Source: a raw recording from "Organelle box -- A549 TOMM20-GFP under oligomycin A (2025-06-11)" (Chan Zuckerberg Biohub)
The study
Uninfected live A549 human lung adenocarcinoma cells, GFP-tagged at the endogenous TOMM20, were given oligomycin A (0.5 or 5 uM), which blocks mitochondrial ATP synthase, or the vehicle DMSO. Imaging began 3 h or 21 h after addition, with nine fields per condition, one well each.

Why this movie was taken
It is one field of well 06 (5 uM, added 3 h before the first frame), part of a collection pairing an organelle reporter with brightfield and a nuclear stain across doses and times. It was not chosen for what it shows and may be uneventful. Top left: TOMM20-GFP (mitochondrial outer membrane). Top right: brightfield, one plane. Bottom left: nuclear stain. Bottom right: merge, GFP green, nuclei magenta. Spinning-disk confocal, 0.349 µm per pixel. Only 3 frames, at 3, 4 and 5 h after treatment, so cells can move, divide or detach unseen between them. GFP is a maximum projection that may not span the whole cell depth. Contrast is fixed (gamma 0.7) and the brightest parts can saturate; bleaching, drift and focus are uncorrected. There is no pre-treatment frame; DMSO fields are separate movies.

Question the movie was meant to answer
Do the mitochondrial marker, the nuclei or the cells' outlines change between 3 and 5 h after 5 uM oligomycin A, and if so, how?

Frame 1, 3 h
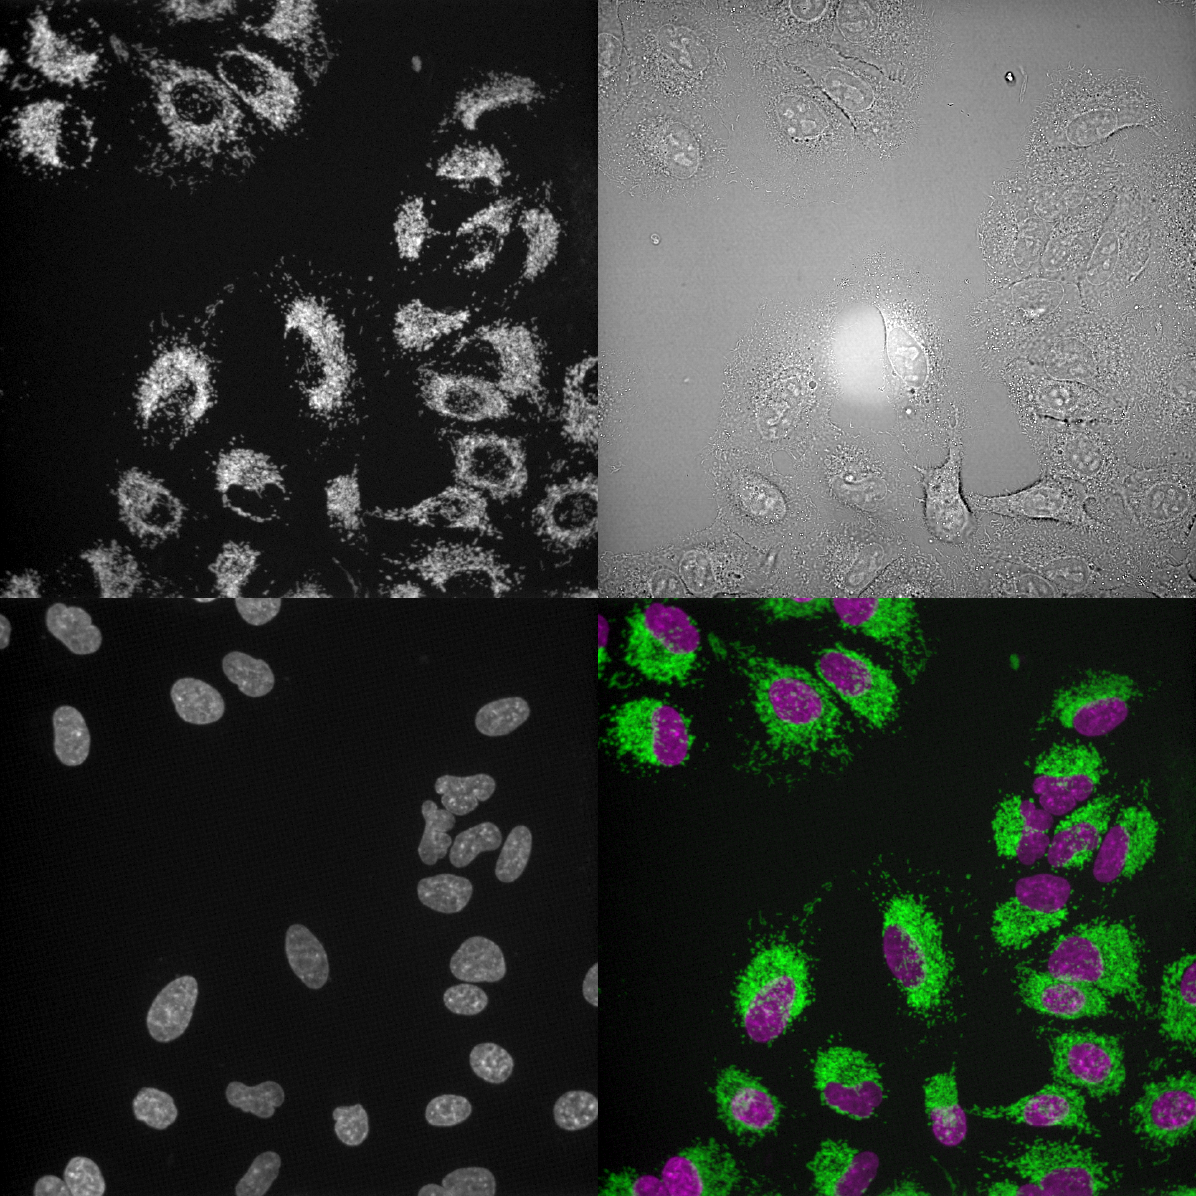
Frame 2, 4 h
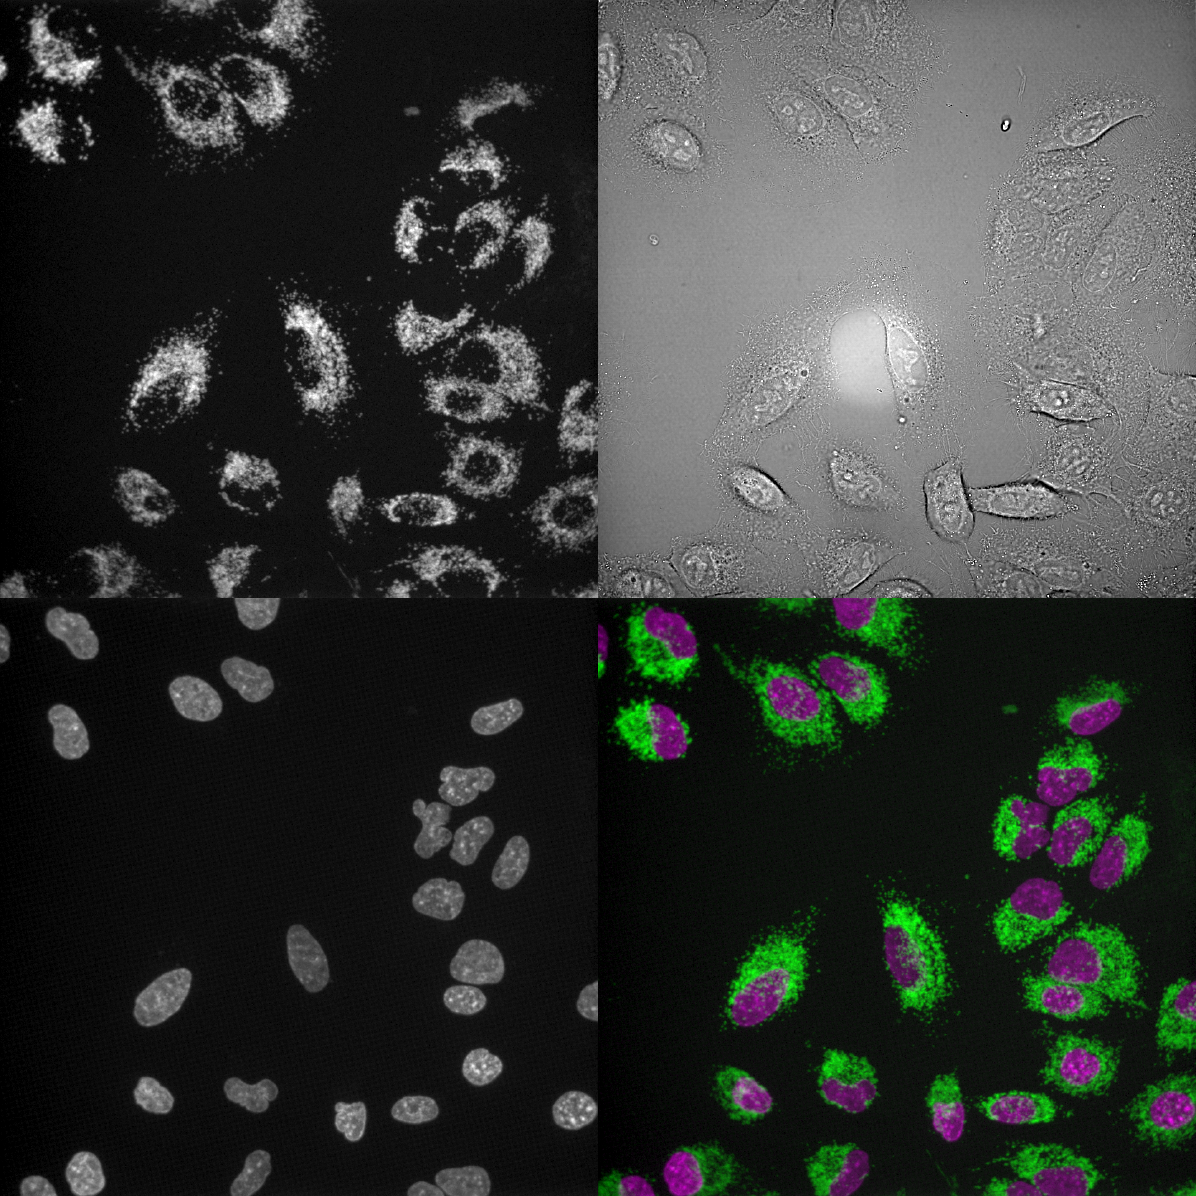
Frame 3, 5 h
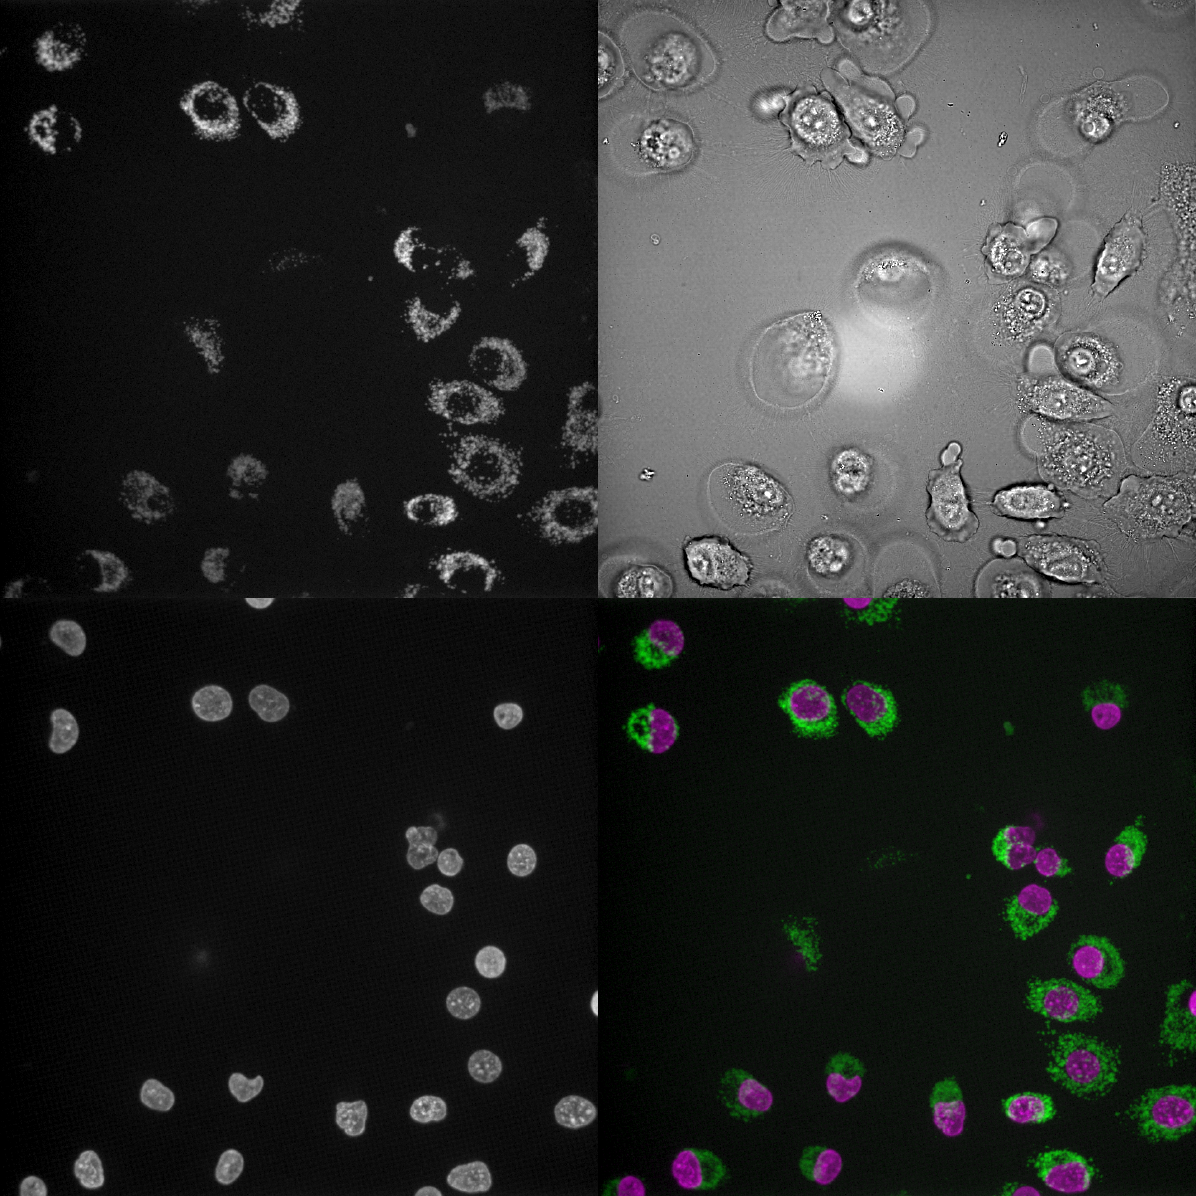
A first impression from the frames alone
Near-synchronous ballooning, with organelles excluded from the clear balloon. Between 4 and 5 h most cells raise large, smooth, clear membrane balloons, while granular cytoplasm and TOMM20-positive mitochondria stay packed around the nucleus. The cell separates into a clear, swollen compartment and a coherent organelle-rich core instead of swelling evenly. Known biology: ATP shortage can disable ion pumps and detach membrane from the actin cortex. Inference: the balloons are still sealed, because they hold smooth round outlines, and the core behaves as a cohesive gel, perhaps held by intermediate filaments. According to the earlier notes, vehicle cells contract without such balloons and cells dosed 21 h before imaging do not balloon. A shared trigger acting on recently blocked cells is therefore possible, but it is not shown here.

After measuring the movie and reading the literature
Some drug-treated cells raise large clear bubbles
Between 4 and 5 hours after a high dose of a drug that blocks mitochondrial energy production, 16 of 38 cells classified in one well had pushed out large clear bubbles while their labelled mitochondria stayed near a shrunken nucleus, which resembles a known swelling injury, although its cause was not tested.

What could not be tested comes first. No ATP sensor, death dye, membrane or actin marker, light-dose series or replicate well is available, so the cause of these balloons is inference. 'Most cells' also fails for large balloons: I classified 16 of 38 cells as ballooned (7 of 17 in this field, 9 of 21 in a second field of the same well), by eye and not blinded. Hourly frames cannot show synchrony within the hour.

The balloons themselves are real. Cells are spread at 3 and 4 h; at 5 h some carry large smooth clear balloons, others small blebs, others only contract. Balloon interiors look nearly like medium in brightfield texture (6.1 against 4.0; granular cores 37.5) and TOMM20 level (17.8 against 15.9; cores 49.4), and the second field agrees with some overlap of ranges. Brightfield is one unprojected plane, so projection did not create the rims. But the GFP projection may miss the top of tall balloons, so mitochondria are shown absent only at the imaged depth, and lost GFP or nuclear signal may be partly depth; two central nuclei left the projection.

The nucleus shrinks to 0.69 and 0.74 of its 4 h area in the ballooning fields, but to 0.78 in vehicle too. Ballooned cells did not shrink their nuclei significantly more than neighbours when paired.

The other wells shape the reading. None of four fields shows a large balloon. DMSO cells in the 3 h arm nevertheless retract, turn spiky and lose TOMM20 signal, so some stress acts without drug. Cells dosed with 5 uM for 21 h contract without balloons; 0.5 uM for 3 h and DMSO at 21 h change little. A plausible account is that oligomycin leaves cells short of energy and a second stress then inflates the membrane, as in oncosis. I give it about 50%. Against it, dose, time and well are confounded, and this well began with the brightest nuclear stain (243 and 310 against 119-202), so dye load or a well accident is a serious rival. Within fields, brightness did not significantly predict injury, so phototoxicity is not shown either.

The sealed-membrane idea is open: ATP-depleted cells can look intact while leaky. A vimentin-held core is untested (a check is only a related case).

The record reports no result. The nearest paper opened, PMC3513597, already describes blebbing after ATP depletion. What remains is a new setting and an unreplicated contrast with vehicle. Replicate wells imaged only at 5 h, with a death dye, would settle whether filming is needed.

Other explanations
1. A peculiarity of this one well, such as medium, osmolarity, temperature or nuclear-dye load (about 25%). For: one well per condition; the ballooning fields began with the brightest nuclear stain (243, 310 versus 119-202). The drug itself might raise dye retention, which is untested. Against: DMSO/3 h stain reached 264 at 4 h and 377 at 5 h without large balloons. 2. Oligomycin alone (about 20%). For: only this well balloons. Against: vehicle also reacts; no balloons at 5 uM/21 h, though adaptation or earlier loss of cells could explain that. 3. Others together about 5%. Gas-bubble death from the nucleus (PMC4480731): against, at least two cells (main label 5, second-field label 16) carry several balloons, and balloon brightness is near medium. Focus or projection artefact: against for the balloons themselves, whose rims are in single-plane brightfield; possible for part of the intensity losses. Phototoxic necrosis is one candidate second hit: photodynamic necrosis gives shrunken nuclei (PMC4284736), but within fields stain brightness did not significantly predict nuclear shrinkage or ballooning. Sealed versus leaky balloons: cannot tell; intact-looking blebs can already be permeable. Vimentin or gel holding the core: untested.

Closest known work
Nearest, opened: PMC3513597, a review of oncosis. Same: energy loss, detached membrane, swelling blebs. Differs: mainly azide with or without 2-deoxyglucose, minutes, other cells; no oligomycin or A549 in the passages read. Left as new: only the setting (5 uM oligomycin, A549, TOMM20 with brightfield) and the contrast with contracting vehicle cells, from one well per condition. Others opened at passages: PMC4284736, HeLa photodynamic necrosis with nuclear pyknosis, different trigger, no balloons in the passages; PMC4480731, UVC/cold-shock bubbling, synchronised but one nuclear gas bubble per cell; PMC10778383, vimentin and blebbing in HT1080, no ATP block; PMC11468280, Hoechst and light toxicity in live imaging, no comparable morphology in the passages. Not opened: PMC6255871 (listing), oligomycin lowers ATP in glioma cells.

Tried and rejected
Within-field stain brightness as predictor of injury: all nuclear-area correlations p>=0.08, but two pointed the phototoxic way (DMSO/3 h rho -0.41, p=0.084; 5 uM/21 h rho -0.34, p=0.080) and the ballooning fields pointed the other way (0.36, p=0.137; 0.36, p=0.081). One of six brightness-texture tests gave p=0.023 (0.5 uM/3 h), uncorrected. Ballooned and other cells began equally bright (p=0.43, 0.33). Balloon-linked nuclear shrinkage: end areas are smaller (118 um2 versus the pooled others, p=0.025; 95 versus 127, p=0.0006), but in the main field the 3 non-blebbing cells (124) match the ballooned (118), and paired shrinkage does not differ (p=0.37, 0.08). Not accepted. Integrated nuclear loss as leakage: rejected, equal in ballooned and other cells (0.62 vs 0.65; 0.74 vs 0.74). TOMM20 loss as drug effect: rejected because vehicle also loses it. Saturation: negligible.

